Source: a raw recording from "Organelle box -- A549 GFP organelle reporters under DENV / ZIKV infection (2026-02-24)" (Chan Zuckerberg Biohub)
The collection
Live A549 human lung adenocarcinoma cells, each well carrying one GFP-tagged organelle marker, were imaged in 3D every 6 hours on a spinning-disk confocal, in two uninfected wells, one Dengue-infected and one Zika-infected well per marker, so that organelles and cell state could be followed with and without virus.

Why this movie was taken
It is one uninfected control field (well B3) of the VPS35 set; nobody chose it for what it shows. Two grey panels show the same field. Left: GFP-tagged VPS35, a marker for retromer / endosomes, as a maximum projection that may not span the whole cell depth, reduced in size, gamma 0.7, fixed contrast; the brightest parts can saturate. Right: label-free phase, one plane, reconstructed from brightfield. The machine-predicted nucleus and membrane channels are not shown. 0.352 µm per pixel. Four frames, at 0, 6, 12 and 18 h after the first; cells can move, divide or detach unseen between them. No correction for bleaching, drift or focus was added.

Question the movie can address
In cells given no virus, what do the VPS35 signal, the cells' shape and the cover of the field do over 18 h, as a baseline for the infected wells?

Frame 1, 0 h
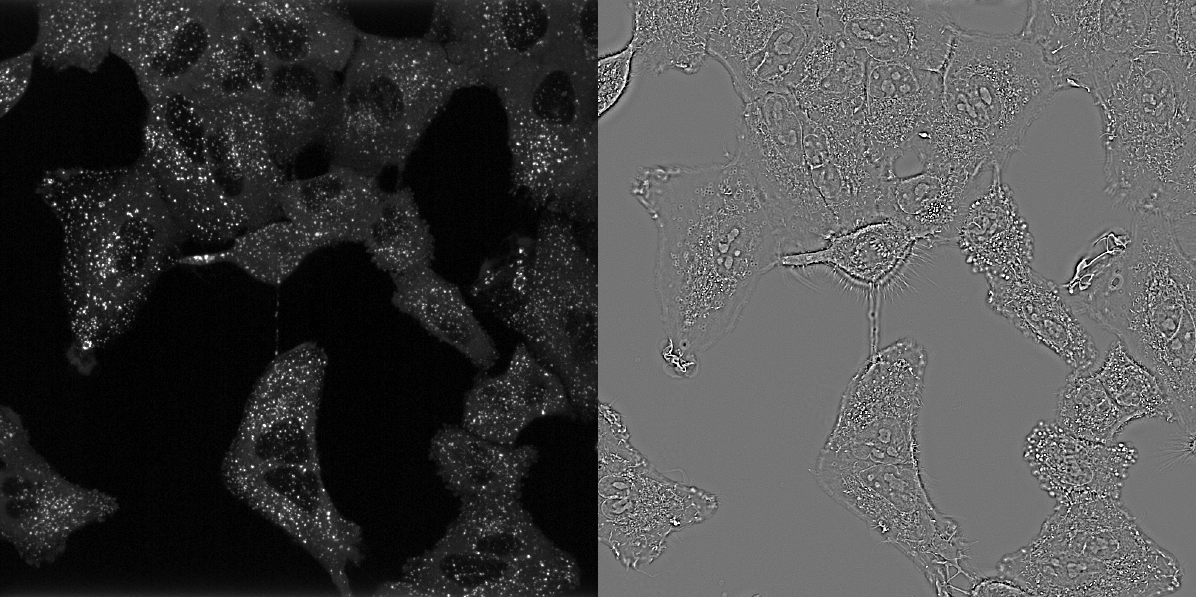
These A549 lung epithelial cells carry GFP on VPS35, the core subunit of retromer. From other work, retromer is recruited from the cytosol to endosomes by Rab7a and Snx3 (PMC6031384), where it pulls receptors out of the path to lysosomes and returns them to the Golgi or plasma membrane. Bright puncta therefore mark retromer-bearing endosomes, and the haze between them is probably the unbound pool. With no virus, this field shows how much both pools and the cell sheet vary on their own.

The cells are attached and subconfluent, covering about 57% of the field as a joined sheet at the top with smaller groups or single cells around open substrate. Retromer is engaged on many small, separate endosomes throughout the cytoplasm, while interphase nuclei stay dark. Puncta brightness differs between neighbours, probably from expression level and cell thickness. One elongated cell body holds two nuclei, so it is either binucleate or a closely apposed pair.

One contracted cell below the sheet is probably in mitosis. It shows no dark nucleus; instead a plate-like band about 9 µm long, resembling aligned or separating chromosomes, excludes VPS35 haze, and haze fills the rest of the cell. Its fringe of fine fibres fits the retraction fibres that dividing cells leave as they release adhesions and round up (PMC9106588), and a thin tether with faint VPS35 links it to the elongated cell. Its retromer is still on discrete endosomes. Near the right edge, beside refractile material, VPS35 rings a vacuole about 4 µm across, so at least one enlarged retromer-bearing compartment, or a damaged cell remnant, is present.

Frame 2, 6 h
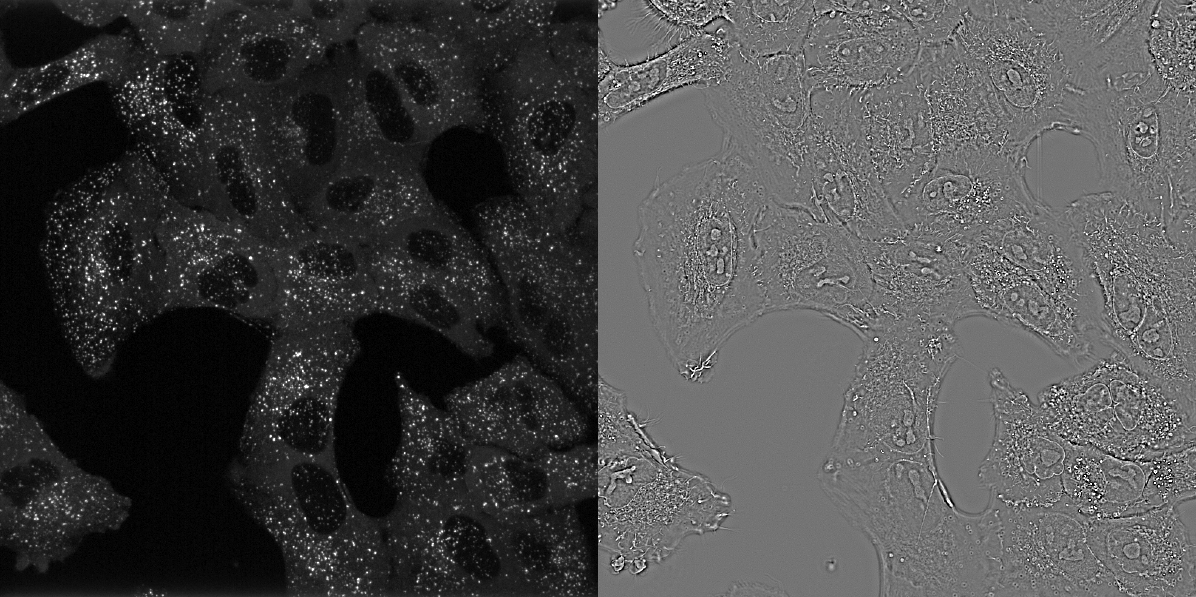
Over these 6 h, the uninfected cells spread and joined, raising cell cover from about 57% to 74% of the field. Compact, rough-edged cells below and beside the sheet have given way to flatter ones. The probable mitotic cell seen at 0 h has most likely finished dividing: two spread, adjoining cells with similar elongated nucleoli now sit on either side of its former place, though 6 h steps prevent secure tracking. Spread cells also touch the elongated pair where the thin tether ran. The upper-right gap has shrunk to a rounded hole, and several free margins are smooth and concave, consistent with edges under actomyosin tension, though actin is not labelled.

Retromer remains on many small, separate endosomes, at nearly the same density per cell area and with the same haze as before, so this reshaping did not visibly disrupt its recruitment. In some joined cells the puncta now gather beside the nucleus, probably as flattening thins the periphery or endosomes move inward along microtubules. Nuclei are better defined, and those of the elongated pair cover clearly more area, consistent with flattening; not every nucleus enlarged.

The VPS35-ringed vacuole and refractile material near the right edge are gone. The enlarged compartment was therefore short-lived or belonged to a remnant that detached; its loss does not tell these apart.

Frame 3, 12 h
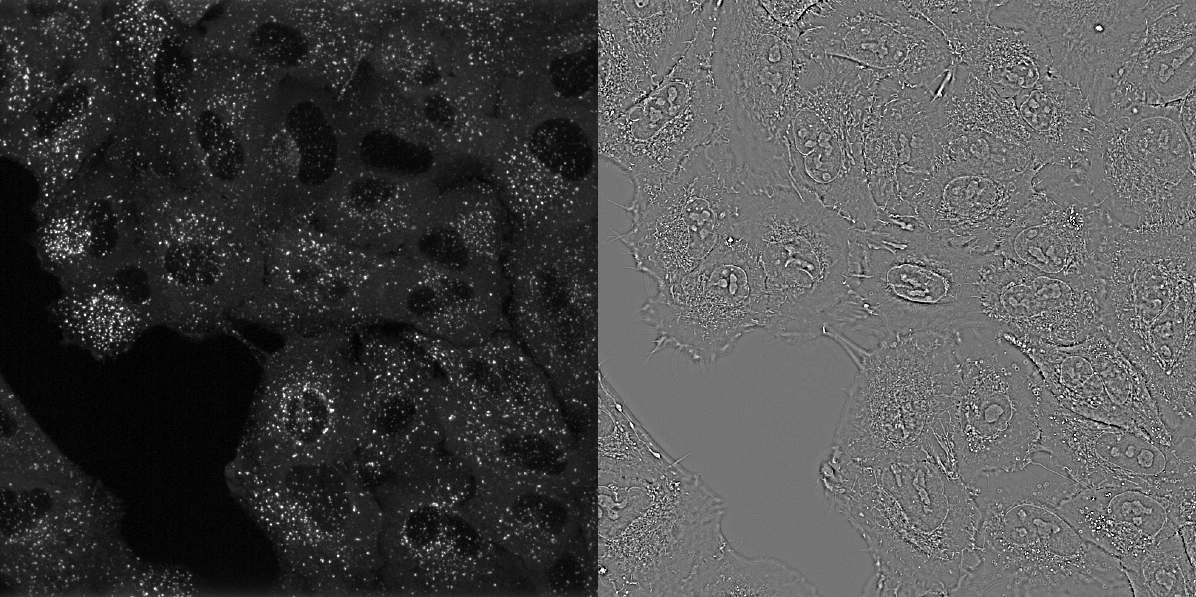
The uninfected sheet keeps closing its gaps. Spreading cells have filled the rounded hole and most of the space beside the elongated pair, leaving thin seams and a small hole crossed by a narrow strand. The main open area is now at lower left. Migration and spreading probably drive this closure, with proliferation possibly contributing.

At the left margin, two smaller adjoining cells occupy the place of the broad, spread cell. They could be daughters of an unseen division, though cell movement could also explain the pair. Each packs its VPS35 puncta densely beside the nucleus, on the side facing open substrate. This may mean endosomes have gathered around a microtubule-organizing centre, but greater local cell thickness would look similar.

One cell of the elongated pair now has puncta ringing its nucleus, while many neighbours keep theirs dispersed. Retromer therefore stays on small, separate endosomes, and their arrangement varies from cell to cell without virus.

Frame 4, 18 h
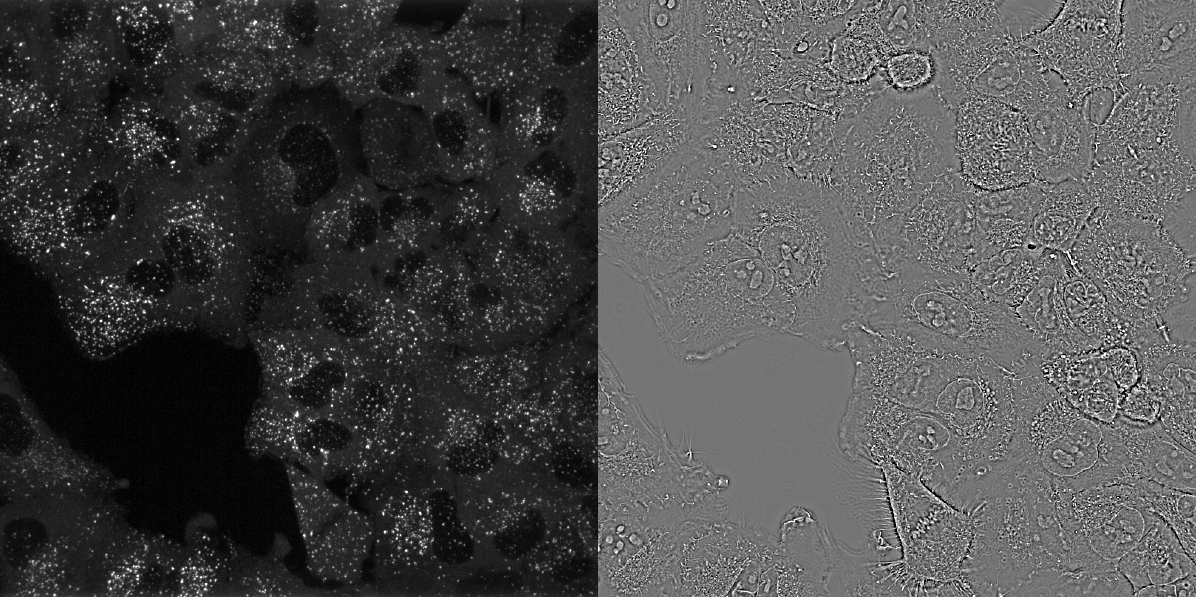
Two cells in this uninfected sheet are dividing as the last gaps narrow. An angular cell at the gap's lower right and another at the top each hold a straight, chromosome-like plate about 12–15 µm long in place of a nucleus, and VPS35 haze drops by about half along it, as expected at metaphase. A compact cell in the upper sheet has lost its nuclear outline and shows a broader VPS35-poor band, so it is probably in mitosis too.

Division also explains the local loss of cover. The angular cell has a straight free edge fringed with retraction fibres, as cells do when they release adhesions to round up, and about 580 µm² of substrate beside it, covered at 12 h, is now bare. The small opening at the top borders the other dividing cell. Elsewhere spreading continues: the strand-crossed hole and most seams have closed and the upper-left margin has pushed into the gap, so total cover still edges up, from about 86% to 88%. Two closely apposed pairs of compact cells, at the top and on the right, could be recent daughters, crowded cells or cells partly detaching.

Retromer stays on discrete endosomes in both clear mitoses, at densities near or above the field average; the probable third has fewer, dimmer puncta. In cells bordering the gap, puncta cluster on its side of the nucleus, possibly reflecting front–rear polarity. The earlier perinuclear ring is no longer recognisable, so such arrangements probably change within hours without virus.

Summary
Retromer, built on VPS35, is known from other work to shuttle between the cytosol and endosomes, where it rescues receptors from lysosomal degradation. In these uninfected A549 cells it stayed on many small, separate endosomes over a dimmer haze, probably the unbound pool, while the epithelium spread and divided around it.

At 0 h the cells formed a joined sheet and scattered groups, and one contracted, fibre-fringed cell was probably in mitosis. By 6 h two spread cells with similar nucleoli flanked its site, probably its daughters, and flatter cells had replaced many compact ones. By 12 h most inner gaps had closed, and puncta packed beside the nucleus in two cells at the free margin. By 18 h the sheet was nearly continuous; two cells held metaphase-like plates, a third was probably mitotic, and substrate was newly bare beside the two plate-bearing cells. Spreading and migration probably drove most closure, with division adding cells and briefly reopening edges. Cells cannot be followed securely across 6 h intervals.

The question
The movie answers this partly. Cell cover rises from about 57% to 74%, 86% and 88%, and three other uninfected fields, one from the same well, also close over 18 h. VPS35 remains punctate throughout: detected puncta stay near 84–92 per 1000 µm² of covered area and the median haze barely changes, with no field-wide loss, dispersal or lasting enlargement of endosomes. One VPS35-ringed vacuole about 4 µm across appears only at 0 h. Arrangement varies between cells: puncta gather beside or around some nuclei at 6–12 h and toward the gap in some edge cells at 12–18 h, while field-wide clumping changes little. Cells mostly flatten, but dividing and compact ones appear too. Infected wells should therefore be compared at matched time and density, with mitotic cells set aside, because their contraction and retraction fibres occur without virus. One field cannot set normal ranges, and projection depth and bleaching limit intensity comparisons.

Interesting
1. Retromer endosomes cluster on the gap-facing side of nuclei in some edge cells (12 and 18 h). This could reflect centrosome-directed polarity during closure; moderate confidence in the pattern, low in the cause, since cell thickness could mimic it. Test: scratch wounds with centrosome and volume markers, then nocodazole.

2. Retromer stays on discrete endosomes in dividing cells (two plates at 18 h, a probable mitosis at 0 h), without an obvious cluster at the expected spindle poles. In other human cells, Rab5 endosomes cluster at the poles on entering mitosis, then disperse and populate the spindle by metaphase (PMC6163544). High confidence in the two plates, moderate in retained recruitment, because rounding thickens the projection; the third, probable mitosis at 18 h has fewer, dimmer puncta. Test: DNA, tubulin and Rab7 markers in full z-stacks every few minutes, with FRAP of VPS35.

3. A large, indented nucleus in the upper sheet has a fine, diffuse VPS35 patch in its concavity (18 h; a similar one at 12 h may be the same cell). The patch could be retromer near the Golgi or centrosome; moderate confidence in its position, low in its identity. Test: co-label with GM130, pericentrin and Rab7.

